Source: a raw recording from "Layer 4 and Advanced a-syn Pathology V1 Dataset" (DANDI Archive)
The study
Alpha-synuclein preformed fibrils, which seed Lewy-like aggregates, were injected into mouse primary visual cortex (V1). Neuronal calcium was then imaged in vivo, in layer 4 at 3-6 months and in Thy1-jRGECO1a mice at an advanced stage, 11-13 months.

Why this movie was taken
It is one of many runs collected to follow V1 activity; this one is a spontaneous run (session 11mpi-spont02) in live Thy1-jRGECO1a mouse 1165, 11 months after injection. Whether this mouse got fibrils or was a control is not stated. jRGECO1a, a red calcium indicator in excitatory neurons, brightens when they fire; it does not label aggregates. Left: two-photon fluorescence, fixed contrast. Right: same field, dF/F against each pixel's 30th percentile in this clip, black 0% to white +76%; fine speckle is noise, embossed edges are tissue motion. The clip covers 59.6 s in 150 frames, about 0.4 s apart, each averaging four raw frames (10 Hz); it is an excerpt, raw frames 1235-1834 of 3000. Frames were rigidly aligned and smoothed in time and space, so brief events are blurred. No scale; orientation may be rotated or mirrored. The excerpt was not chosen for its content.

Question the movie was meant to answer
What spontaneous calcium activity, if any, do excitatory neurons in this V1 field show, where and when?

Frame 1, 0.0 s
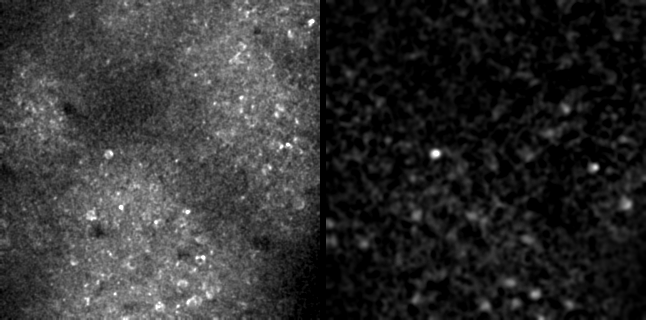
This is excitatory circuitry in the visual cortex of an aging mouse, where pyramidal cells expressing jRGECO1a sit in a felt of labelled dendrites and axons. When a cell spikes, voltage-gated channels admit calcium, the indicator binds it and brightens, and pumps and buffers then clear the calcium over hundreds of milliseconds or longer. With no stimulus programmed, firing must come from recurrent cortical input, thalamic drive and brain state. The study asks whether advanced alpha-synuclein pathology alters such activity, but this mouse's treatment is unknown and aggregates are not labelled.

Several cell bodies look like rings, as expected when the indicator fills cytoplasm and is excluded from the nucleus. The small dark gaps are probably blood vessels, and the broader dim areas probably lie under surface vessels. Compact bright specks may be indicator trapped in lysosomes, or age-related lipofuscin, so resting brightness alone does not mean firing.

Activity is sparse at the start. One rounded soma beside the large dim area is strongly above its own baseline, and a few others, toward the opposite side and in the cell-rich region below, are more weakly raised. Most neurons and the neuropil stay near baseline, so there is no field-wide synchronous event. Whether these calcium signals are rising or decaying cannot be told from one frame.

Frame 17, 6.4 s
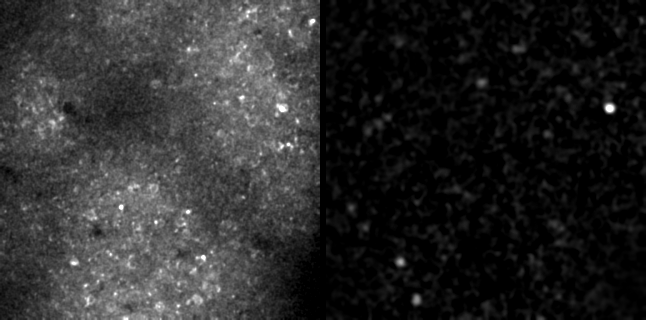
Activity passes from one scattered pyramidal cell to another, with no wave or shared burst. The soma beside the large dim area falls almost to baseline by 1.2 s and returns modestly at 1.6-2.0 s, so its signal was a transient and not fixed brightness. A cell at the edge of the cell-rich region flares at 1.6-2.4 s, and others near the lower border and in the cluster across the dim area follow from 2.8 s. A soma on the opposite side, raised briefly at 0.8-1.2 and 4.4 s, climbs from 5.6 s and is now the strongest.

The indicator is fast: in visual cortex of Thy1-jRGECO1a mice the half-decay is 110-180 ms (PMC6181368), so a signal that outlasts about a second here needs further spikes. A lower-border cell is strong at 2.8-4.0 s, sags by 4.4 s and rises again at 5.2-6.0 s, and the cluster cell also fires twice, at 3.2-4.0 and 5.2-5.6 s. The edge cell instead holds a low signal from 3.6 s, probably through scattered spikes. The neuropil stays near baseline, which favours sparse, independent firing over a strong common drive. Pathology cannot be inferred from this.

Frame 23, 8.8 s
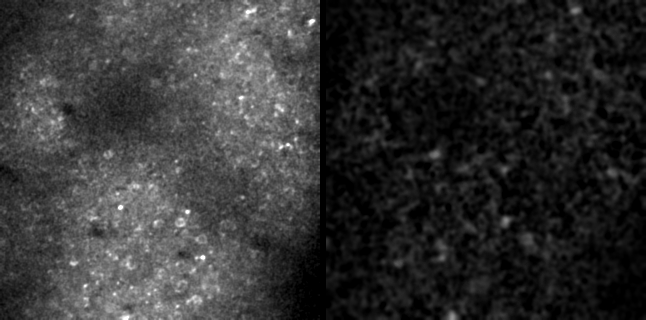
Sparse firing moves to other pyramidal cells as the earlier transients end. The soma on the opposite side stays strong through 7.2 s, then sinks almost to baseline by 8.4 s, fitting calcium clearance once its burst stops. The two lingering somata in the cell-rich region fade by 7.2 s, so their elevation lasted seconds but was not permanent. A cell at the far border of that region brightens at 7.2 s, is strong from 7.6 to 8.4 s and has fallen by about half at 8.8 s, probably another spike burst. A soma on the region's flank rises modestly at 8.4 s.

By 8.8 s no cell dominates, but a faint lift of a few percent spreads through tissue and several ring-shaped somata stand out more clearly. Resting rings and specks remain about as sharp as in the quiet moments before, so a focus shift is unlikely to be the main cause. Weak shared input raising calcium in the neuropil is plausible, although with so few cells firing it is not secure evidence of synchrony.

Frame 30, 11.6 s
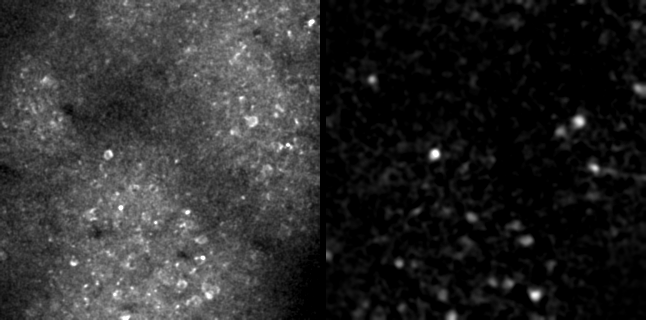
Many pyramidal cells now become active within about two seconds, the broadest recruitment so far. The soma beside the large dim area, which fired at the start, climbs from a weak signal at 8.8 s and is strong from 10.0 s onward. A cell on one side of the cell-rich region is strong by 10.0 s and one on the other by 10.4 s. An adjacent pair on the opposite side joins at 10.8-11.2 s, and the far-border cell, which fired at 7.6-8.4 s, fires again. At 10.8-11.2 s about sixteen cells are raised together, against only a few at any earlier moment.

The cells then diverge: the pair of early cells in the cell-rich region declines by 11.6 s, while another near its lower edge has just become strong. Such staggered rises and falls are hard to explain by a focus shift alone.

A brief shared input or more excitable brain state probably recruits this subset. A diffuse lift of several percent accompanies the peak and has gone by 11.6 s, as expected if neuropil carries part of the same drive. Most neurons still stay quiet, so this is partial co-recruitment and not a field-wide burst; the earlier picture of independent firing now needs room for coordination.

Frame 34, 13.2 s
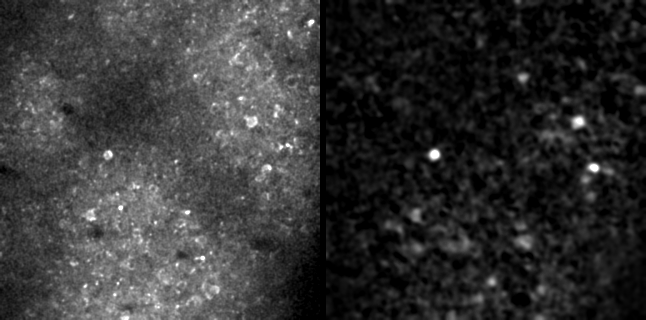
The clustered recruitment narrows to a few persistently active pyramidal cells. The soma beside the large dim area has stayed strong since 10.0 s, more than three seconds, probably because repeated spikes keep replenishing its calcium. On the opposite side, one soma strengthens and stays high, while its neighbour sags from 12.0 to 12.8 s without reaching baseline and recovers by 13.2 s, suggesting renewed firing. The cell near the lower edge of the cell-rich region peaks at 12.0 s, halves by 12.8 s and is close to baseline by 13.2 s, so these neurons do not share one time course.

From 12.4 s a diffuse lift returns, with broad weak patches in the cell-rich region and near the opposite-side cells. Shared input could be raising neuropil calcium. Over the same second, however, resting rings and specks match their usual appearance less well and a dark, soma-sized spot opens near the lower edge, favouring some tissue movement or focus shift, perhaps because the animal moves. The weaker new signals, including a soma above the opposite-side cells, are therefore less secure than the sustained ones.

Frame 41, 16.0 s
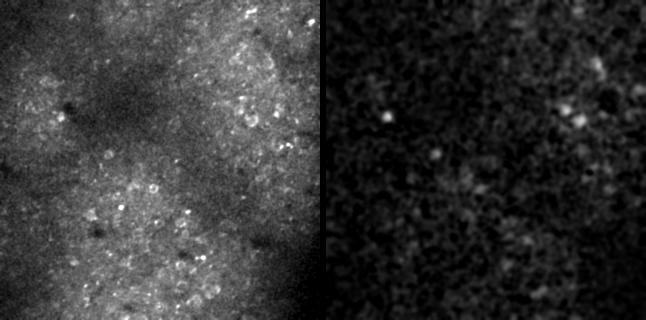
The coordination renews, then winds down. At 14.0-14.4 s a second peak nearly matches the one at 11 s, with more than ten cells raised together. The soma beside the large dim area and both opposite-side cells are still strong while two more pyramidal cells join: one on the cell-rich region's flank, from 13.6 s, and one close to the long-active soma. Both are gone by 15.2 s, fitting short spike bursts, and another soma in that region has taken over.

One opposite-side cell fades steadily from 14.8 s, while the upper one drops then holds a middling signal to 16.0 s, its nuclear ring reappearing as cytoplasmic indicator dims. The soma beside the dim area stays strong for over five seconds and is sinking by 16.0 s, probably because its spiking stops.

Resting structure matches its usual pattern least well at 13-15 s and recovers by 16.0 s, so the tissue probably moved while firing was high. Arousal or body movement could produce both, but neither was recorded. Fewer cells are active as a soma across the dim area, beside a probable vessel, newly fires at 16.0 s.

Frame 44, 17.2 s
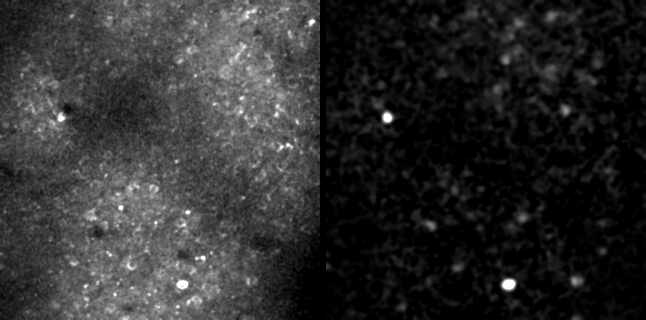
A few pyramidal cells re-engage as a diffuse signal sweeps the whole field and then recedes. The soma beside the probable vessel intensifies from 16.0 to 16.4 s and is still strong at 17.2 s, probably because several spikes add calcium faster than it is cleared. One opposite-side cell flares with it at 16.0-16.8 s and has mostly faded by 17.2 s, while its neighbour sinks from 16.4 s, so even adjacent cells keep separate time courses. In the cell-rich region, an upper soma peaks at 16.4 s and is nearly gone by 17.2 s, while another near the lower edge is quiet at 16.4 s and then bursts vigorously.

The tissue background brightens by about a tenth at 16.4 s, the largest lift so far, and even the large dim area shares it. It is back near baseline by 17.2 s. Broad drive to dendrites and axons, including some outside this plane, could do this. The lift is much larger than the handful of active somata would suggest, however, so blood-flow changes or movement may contribute. The strong, staggered somatic transients are secure either way.

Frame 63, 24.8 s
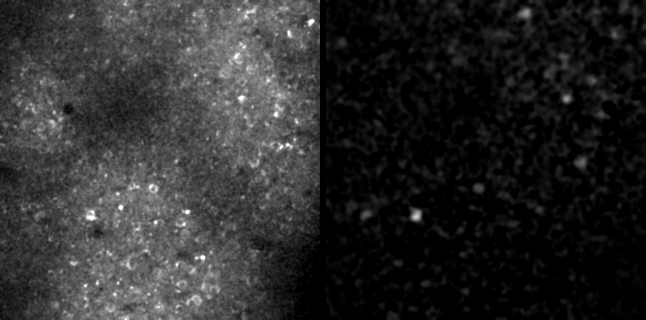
The episode ends in a deep lull, and firing then returns in a scattered group of pyramidal cells. By 18.4 s almost every cell is silent and the whole field has dropped several percent below its usual level. Loss of background spiking in neuropil could cause this, as could vessel dilation, which dims two-photon fluorescence in awake cortex (PMC12119086).

At 19.2-20.0 s the vessel-side soma and the distant opposite-side cell that flared with it at 16.4 s rise together again, nearly alone. This hints at shared input, though two coincidences could be chance. Another cell in the cell-rich region fires strongly at 20.8 s.

From 21.6 to 22.8 s strong signals coincide in the cluster across the dim area, on the opposite side and in two adjacent lower-edge cells. One of those is the cell that burst at 17.2 s, so a neuron can fire again within about five seconds. Its neighbour is already at full signal by 21.2 s, so onset was not simultaneous. Most neurons stay quiet.

These peaks have largely collapsed by 23.6 s, and by 24.8 s one modest soma leads. An opposite-side cell raised at 22.8-24.0 s is then silent; resting structure is unchanged, so it has probably just stopped firing.

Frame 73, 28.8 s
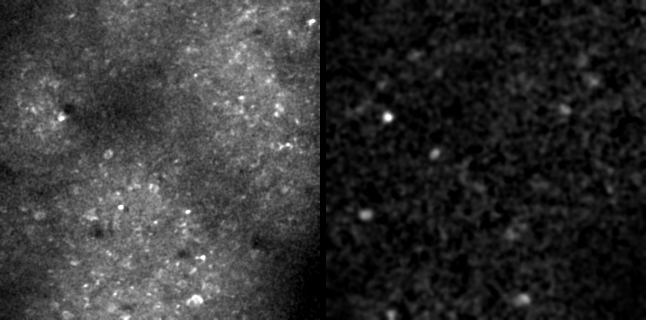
The circuit stays in a sparse mode, and two pyramidal cells in the cell-rich region each fire twice in close succession. The soma leading at 24.8 s peaks at 25.2 s, falls to baseline by 26.0 s and flares again at 27.2-27.6 s. A ring-shaped neighbour peaks near 25.6 s, is quiet by 26.8 s and peaks again near 28.0 s. The second cell lags the first both times, so shared input or a local connection is possible, but two repeats could be chance. Each return from baseline probably marks a fresh spike burst after calcium clearance.

The vessel-side soma is weakly raised at 27.6-28.0 s and becomes the strongest cell at 28.8 s, probably a real burst. A cell near the lower border is raised at 25.6 s, sinks close to baseline by 26.4 s and returns at 28.0-28.8 s, so it too fires in separate bursts.

At 28.8 s the long-active soma from 10-16 s, at the edge of the large dim area, starts to rise again after more than ten silent seconds. Resting structure looks much as before, so the two bursting cells' loss fits rapid calcium clearance and needs no focus shift.

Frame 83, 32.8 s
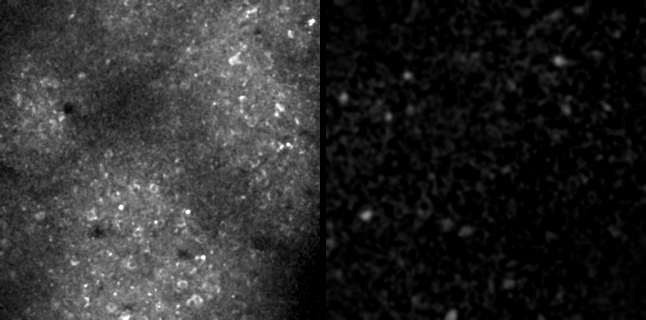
Sparse firing keeps passing among pyramidal cells, then ebbs. The long-active soma bordering the large dim area peaks at 29.2-29.6 s and is nearly gone by 30.8 s, a much shorter event than its earlier one. A lower-edge cell and the vessel-side soma are also strong then, and the vessel-side soma's distant partner on the opposite side is modestly raised with it. The vessel-side soma drops almost to baseline by 30.0 s, which its indicator allows: half-decay in such mice is 110-180 ms (PMC6181368), so most of the fall needs only that spiking stops.

Near the lower border, two cells become the strongest at 30.4-31.2 s, with others weaker. A ring-shaped cell in the upper cell-rich region fires at 30.8-31.6 s and dims by 32.0 s, when the vessel-side soma weakly returns, again with a faint partner signal at 32.4 s. The staggering continues without a wave or field-wide burst.

Two neighbours at that region's flank alternate, one active at 28.8 s and 32.0-32.8 s, the other at 30.8-31.6 s; one alternation could easily be chance. By 32.8 s only modest signals remain, including a new opposite-side cell, so the circuit is probably entering another lull.

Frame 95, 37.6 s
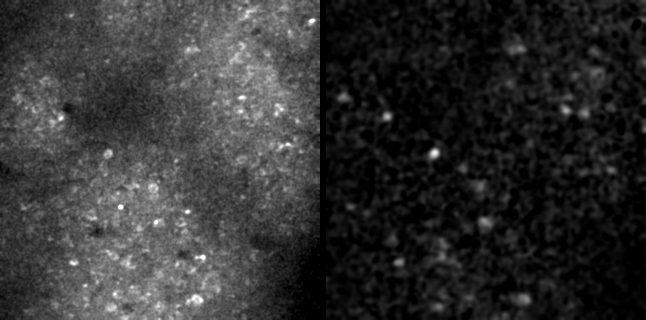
The circuit stays in a lull, with only a few pyramidal cells active at once, then recruits two separate groups in quick succession. Two modest signals persist to 33.6 s and are gone by 34.4 s. One lower-edge cell and one opposite-side cell take turns at 33.6 and 34.4 s. At 35.2-35.6 s a neighbour of the vessel-side soma fires while that soma itself stays silent, so even adjoining cells there are driven separately.

At 36.0 s a strong opposite-side soma coincides with several scattered cells in the cell-rich region, so a brief shared input or more excitable state probably reaches this subset. By 36.8 s nearly all have collapsed while resting structure is unchanged, which suggests short bursts followed by rapid clearance.

At 37.6 s a mostly different set is raised. The strongest is again the long-active soma at the edge of the large dim area. The vessel-side soma and two opposite-side neighbours, one of them its repeated distant partner, are weaker. The background rises at both peaks, so weak neuropil input is possible. Resting rings and bright structures begin to change at 37.6 s, so tissue movement makes the weaker signals less secure.

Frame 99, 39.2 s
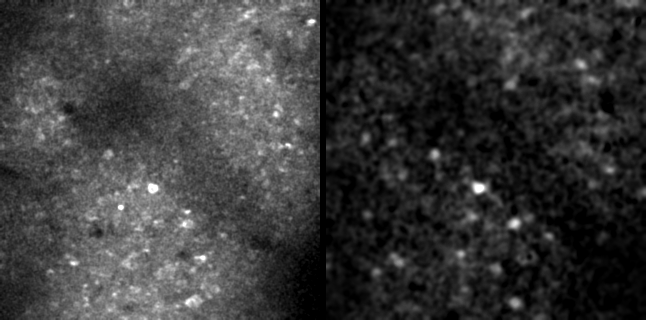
A second broad recruitment gathers, and the signals I called less secure at 37.6 s are probably real. The opposite-side pair stays raised together to 38.0 s, then fades by 38.8 s, fitting calcium clearance after shared or closely timed bursts. The vessel-side soma instead strengthens to 38.4 s and is almost gone by 39.2 s, while another opposite-side soma builds to a peak near 38.4-38.8 s. The soma bordering the large dim area stays high to 38.8 s before weakening, probably through repeated spiking.

At 39.2 s a ring-shaped soma in the upper cell-rich region flares within one frame to become the strongest cell, as expected from a vigorous burst, and a cell on the region's opposite-facing flank joins it. The tissue background is now about a tenth above its usual level, matching the lift at 16.4 s, so widespread input to the neuropil may be arriving. However, resting structure matches its usual pattern as poorly as at any point so far, several bright specks blur, and a soma-sized dark spot has widened on the opposite side. Tissue movement therefore accompanies the rise, perhaps because the animal moves, and the weakest new signals remain uncertain.

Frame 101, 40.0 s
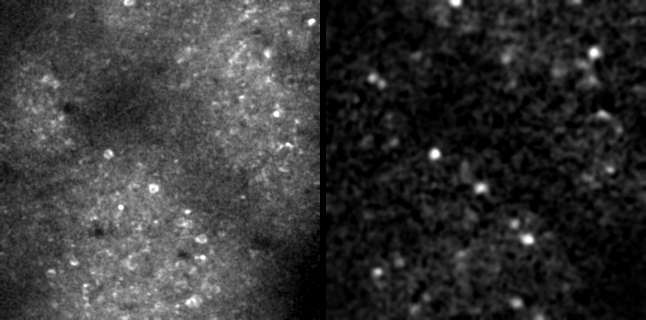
The recruitment peaks while the shared lift crests and starts to recede. At 39.6-40.0 s about ten pyramidal cells are raised together, the most since the 11-14 s episode, yet most neurons stay quiet, so it does not become a field-wide burst. The diffuse lift is greatest at 39.2-39.6 s and falls by 40.0 s.

The ring-shaped soma in the upper cell-rich region holds its peak through 39.6 s, then dims by 40.0 s as its dark nucleus reappears, fitting calcium clearance after a burst. A faint process leaving it fades too: probably a dendrite carrying calcium from the same spikes. The soma bordering the large dim area is modest until 39.6 s, then flares, probably through renewed spiking. An upper opposite-side cell and one at the field's far edge also become strong by 40.0 s, as an adjacent pair across the dim area rises modestly.

On the flank facing the opposite side, one cell peaks at 39.2-39.6 s and its neighbour at 40.0 s. These are not the two flank cells that alternated at 28.8-32.8 s, and their signals overlap at 39.6 s, so this is a staggered sequence and not alternation. Resting structure is still disturbed, so tissue movement may exaggerate the weaker joint onsets.

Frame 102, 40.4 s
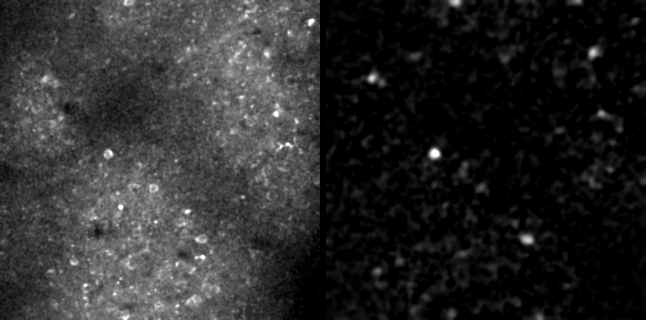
The brief recruitment is collapsing as most of these pyramidal cells probably stop spiking and clear their calcium, while a few outlast the rest. The ring-shaped soma in the upper cell-rich region falls from strong to near baseline within one frame. Its cytoplasmic ring and dark nucleus stay in view, so this cell has not simply left focus, and calcium clearance after its burst is the likelier cause.

The soma bordering the large dim area stays near its peak, which suggests continued firing. The flank cell that had just brightened dims only a little and keeps its ring, while its neighbour drops almost to baseline. The upper opposite-side cell and the far-edge cell also weaken. In the pair across the dim area, one cell gains slightly as the other fades, so even these neighbours diverge.

The diffuse background darkens across the field, so any shared drive is ebbing, although a small focus change could contribute.

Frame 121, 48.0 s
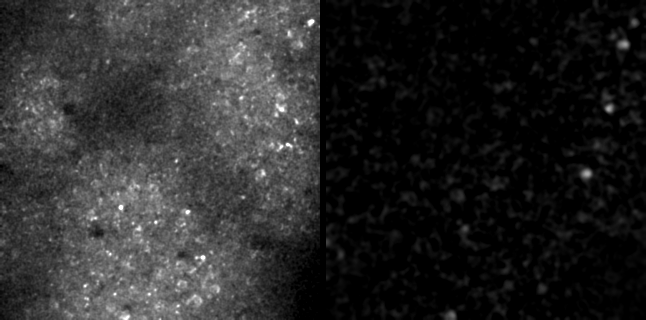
The recruited group falls quiet, and firing resumes as a weaker, shifting relay among pyramidal cells. By 41.6 s almost every signal has collapsed and the whole field sits about a tenth below its usual level, recovering only by about 43.5 s. As at 18.4 s, a broad lift is followed by a broad undershoot. Resting structure is back to normal, so silenced neuropil or dilated vessels are more likely causes than focus. The soma bordering the large dim area drops to a modest signal, still visible at 42.8 s and lost by 44.0 s.

A lower-edge cell then fires strongly at 42.4-42.8 s and has nearly faded by 43.6 s. At 44.0 s a cell on the inner border of the opposite side leads and the upper ring-shaped soma rises modestly again. Neighbouring flank cells are weakly active one after another in this stretch, but they are not one repeating pair, so alternation is not shown.

At 46.4 s the far-border cell that fired at 8 and 11 s becomes the strongest, with several weaker cells and a small diffuse lift, so faint shared input is possible. By 48.0 s the cell-rich region is nearly silent, while three separated opposite-side cells are modestly active.

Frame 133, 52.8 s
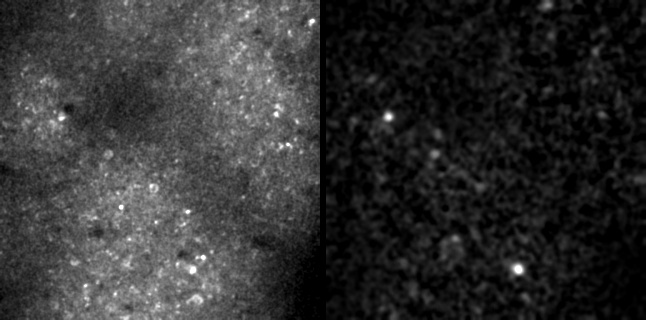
The circuit keeps its sparse relay going, then two strong pyramidal cells overlap. Two of the three opposite-side somata fade by 48.8 s while the third strengthens, and it is gone by 49.6 s, fitting separate spike bursts followed by calcium clearance.

The vessel-side soma fires from 49.2 s, peaks at 50.0 s, is still raised at 50.4 s with a weaker neighbour, is lost by 51.2 s and flares again by 52.8 s. Repeated returns to baseline suggest that this cell fires in short bursts. Its usual partner on the opposite side barely responds at 49.6-50.0 s, so the two are not locked together. Between these events, a ring-shaped cell on the inner border of the opposite side holds a signal from 51.2 to 52.0 s.

A lower-edge cell, quiet at 52.0 s, is already strong at 52.4 s, when the vessel-side soma has barely begun to rise, so their onsets differ. At 52.8 s a soma bordering the large dim area rises modestly and the tissue lifts diffusely by several percent, so shared input is possible. A small movement could contribute to this abrupt lift, leaving it and the weaker signals insecure.

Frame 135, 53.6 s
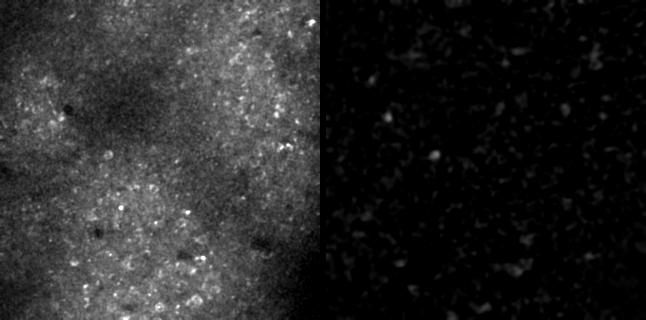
The two strong pyramidal cells stop together but clear at different rates, so the joint recruitment was brief. The lower-edge cell falls by roughly half by 53.2 s and leaves only a faint, smeared patch by 53.6 s. This stepwise loss fits calcium clearance after a burst, although the smear suggests that tissue movement contributes. The vessel-side soma is still strong at 53.2 s and modest at 53.6 s, so it probably spiked slightly longer.

The soma bordering the large dim area, which I called insecure, is probably truly active: it strengthens to 53.2 s as the other two fade, then leads weakly at 53.6 s, with its cell body in view throughout. Its later peak argues against one perfectly synchronous volley, though shared input with staggered responses remains possible.

The diffuse lift has reversed by 53.6 s, so any neuropil drive did not spread. However, vessel gaps sharpen and new rings appear, so a focus shift may exaggerate this darkening and the late losses.

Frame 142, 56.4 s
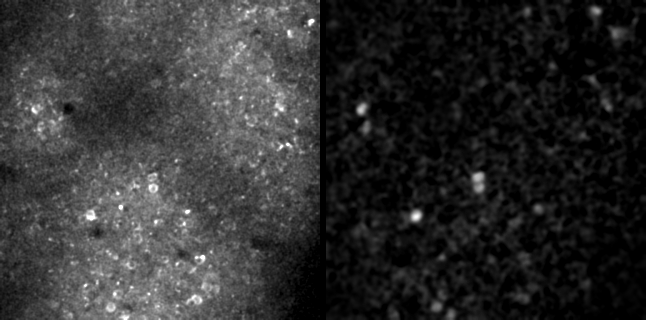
The circuit drops into near-silence, then recruits pyramidal cells in a staggered sequence, another short excitable episode. At 54.0 s almost no cell is raised; the soma bordering the large dim area is near baseline with its ring still in view, so calcium clearance is the likelier cause.

By 55.2 s an adjacent pair across the dim area fires. The lower cell leads, the upper peaks at 55.6-56.0 s, and both are falling by 56.4 s. A lower-edge soma is also strong at 55.2 s and fades as its neighbour becomes comparable at 56.0 s. The flank cell instead builds from 55.6 s to become the strongest, probably through repeated spikes, while two touching somata in the upper cell-rich region rise together from 56.0 s.

The neuropil lifts gradually by a few percent too, so shared input with different delays is plausible. Resting structure keeps its usual sharpness through the sequence, so a focus shift is unlikely to have produced these gains. Far fewer cells join than at 11-14 or 39.6-40.0 s.

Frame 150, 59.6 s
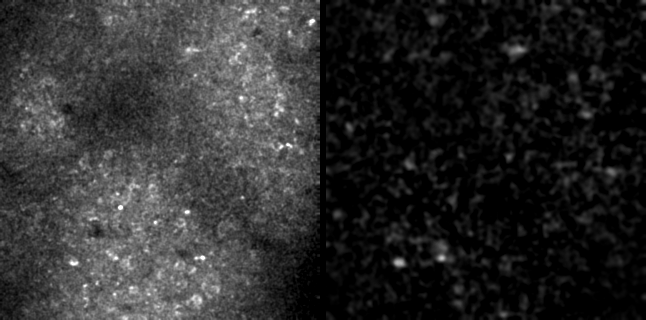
The episode peaks in two pyramidal cells, then breaks up into a brief relay and ebbs. The lower of the touching somata reaches its maximum at 56.8 s while its partner gains nothing, so the two are not locked together. The flank cell, still strong then, is lost by 57.6 s, when the lower touching soma is only modest with its ring in view, fitting calcium clearance after a burst.

An opposite-side cell is strong at 57.2-57.6 s and gone by 58.4 s. The soma at the edge of the large dim area, the one that fired so long at 10-16 s, rises again from 58.0 s, peaks at 58.4 s and nearly fades by 59.2 s, when the circuit is almost silent.

At 59.6 s two modest lower cell-rich signals brighten; the closing frame is noisier than those before it, so they are uncertain. Across the clip, sparse, staggered firing dominates. Two broader episodes, at about 10-16 and 38-40 s, recruit many cells under a diffuse lift and end in a field-wide undershoot. Even these leave most neurons quiet, and the clip cannot reveal the mouse's treatment.

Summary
Excitatory neurons of this aging visual cortex fire sparsely. When one spikes, calcium enters, jRGECO1a brightens, and clearance returns it towards baseline. Because half-decay in Thy1-jRGECO1a visual cortex is 110-180 ms (PMC6181368), signals lasting seconds imply repeated spiking. Typically a handful of scattered somata are raised at once, without a visible wave.

Two broader episodes stand out. In the first, about sixteen cells are raised together at 10.8-11.2 s and about thirteen at 14.4 s; in the second, about ten at 39.6-40.0 s, compared with about three at a typical moment. A diffuse lift of about a tenth crests at 16.4 s and again at 39.2-39.6 s, and each is followed by a field-wide drop below the usual level, at 18.4 and 41-42 s. Onsets within episodes are staggered, and most neurons stay quiet even then. Resting structure is most disturbed at 12-15 and 38-40 s, so the tissue probably moved. A change of arousal or body movement would explain firing, lift and movement together, but behaviour is not reported here. Smaller co-recruitments occur near 21.6-22.8, 36.0, 46.4 and 55-57 s. By 59.2 s the circuit is almost silent.

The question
The movie answers this well for where and when, less well for why. Strong somatic transients appear across the cell-rich region, in the cluster across the dim area, beside a probable vessel and on the opposite side. One soma at the edge of the large dim area recurs most conspicuously: 0.0, 8.8-16.0, 28.8-30.4, 37.6-42.8, 53.2 and 58.0-58.8 s. Activity is distributed and mostly staggered, with two episodes of partial co-recruitment and no field-wide burst of somata. The diffuse lift is real in the recording, but neuropil calcium, movement and blood flow cannot be separated. Spike counts and sub-second order cannot be read from smoothed dF/F. A similar link between diffuse lift and cell recruitment appears in another run from this mouse and in two other mice of unstated treatment, so it is not evidence of pathology.

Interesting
The lift and undershoot bracket both large episodes. Broad input to dendrites and axons followed by silence is one reading; vessel dilation, which dims two-photon fluorescence in awake cortex (PMC12119086), is another. Confidence is high that the sequence occurs twice, low on cause. Pupil and running records, with a calcium-independent fluorophore in the same cells, would separate these.

The vessel-side soma and a distant opposite-side cell repeatedly rise together: 16.0-17.2, 19.2-20.0, 28.8-29.6, 32.4 and 37.6-38.4 s, weakly at 53.2 s and hardly at all at 49.6-50.0 s. Shared input is possible, but the match is not exceptional once all cell pairs are considered, so confidence is modest. The rest of the recording would test it, and then paired recording or stimulation of one cell.

Two neighbours on one flank alternate once, at 28.8-32.8 s; later exchanges on the flanks involve other cells, so competition between fixed partners is not supported.

Several compact specks stay bright while their dF/F never exceeds about a quarter. Indicator accumulates in lysosomes in these mouse lines (PMC6181368), and ageing mouse cortex also autofluoresces in neurons, glia and vessel cells (PMC10067636). I am moderately confident that they are not spiking. Spectral imaging, indicator-negative age-matched mice and LAMP1 staining could identify them; alpha-synuclein staining would test any link to aggregates.

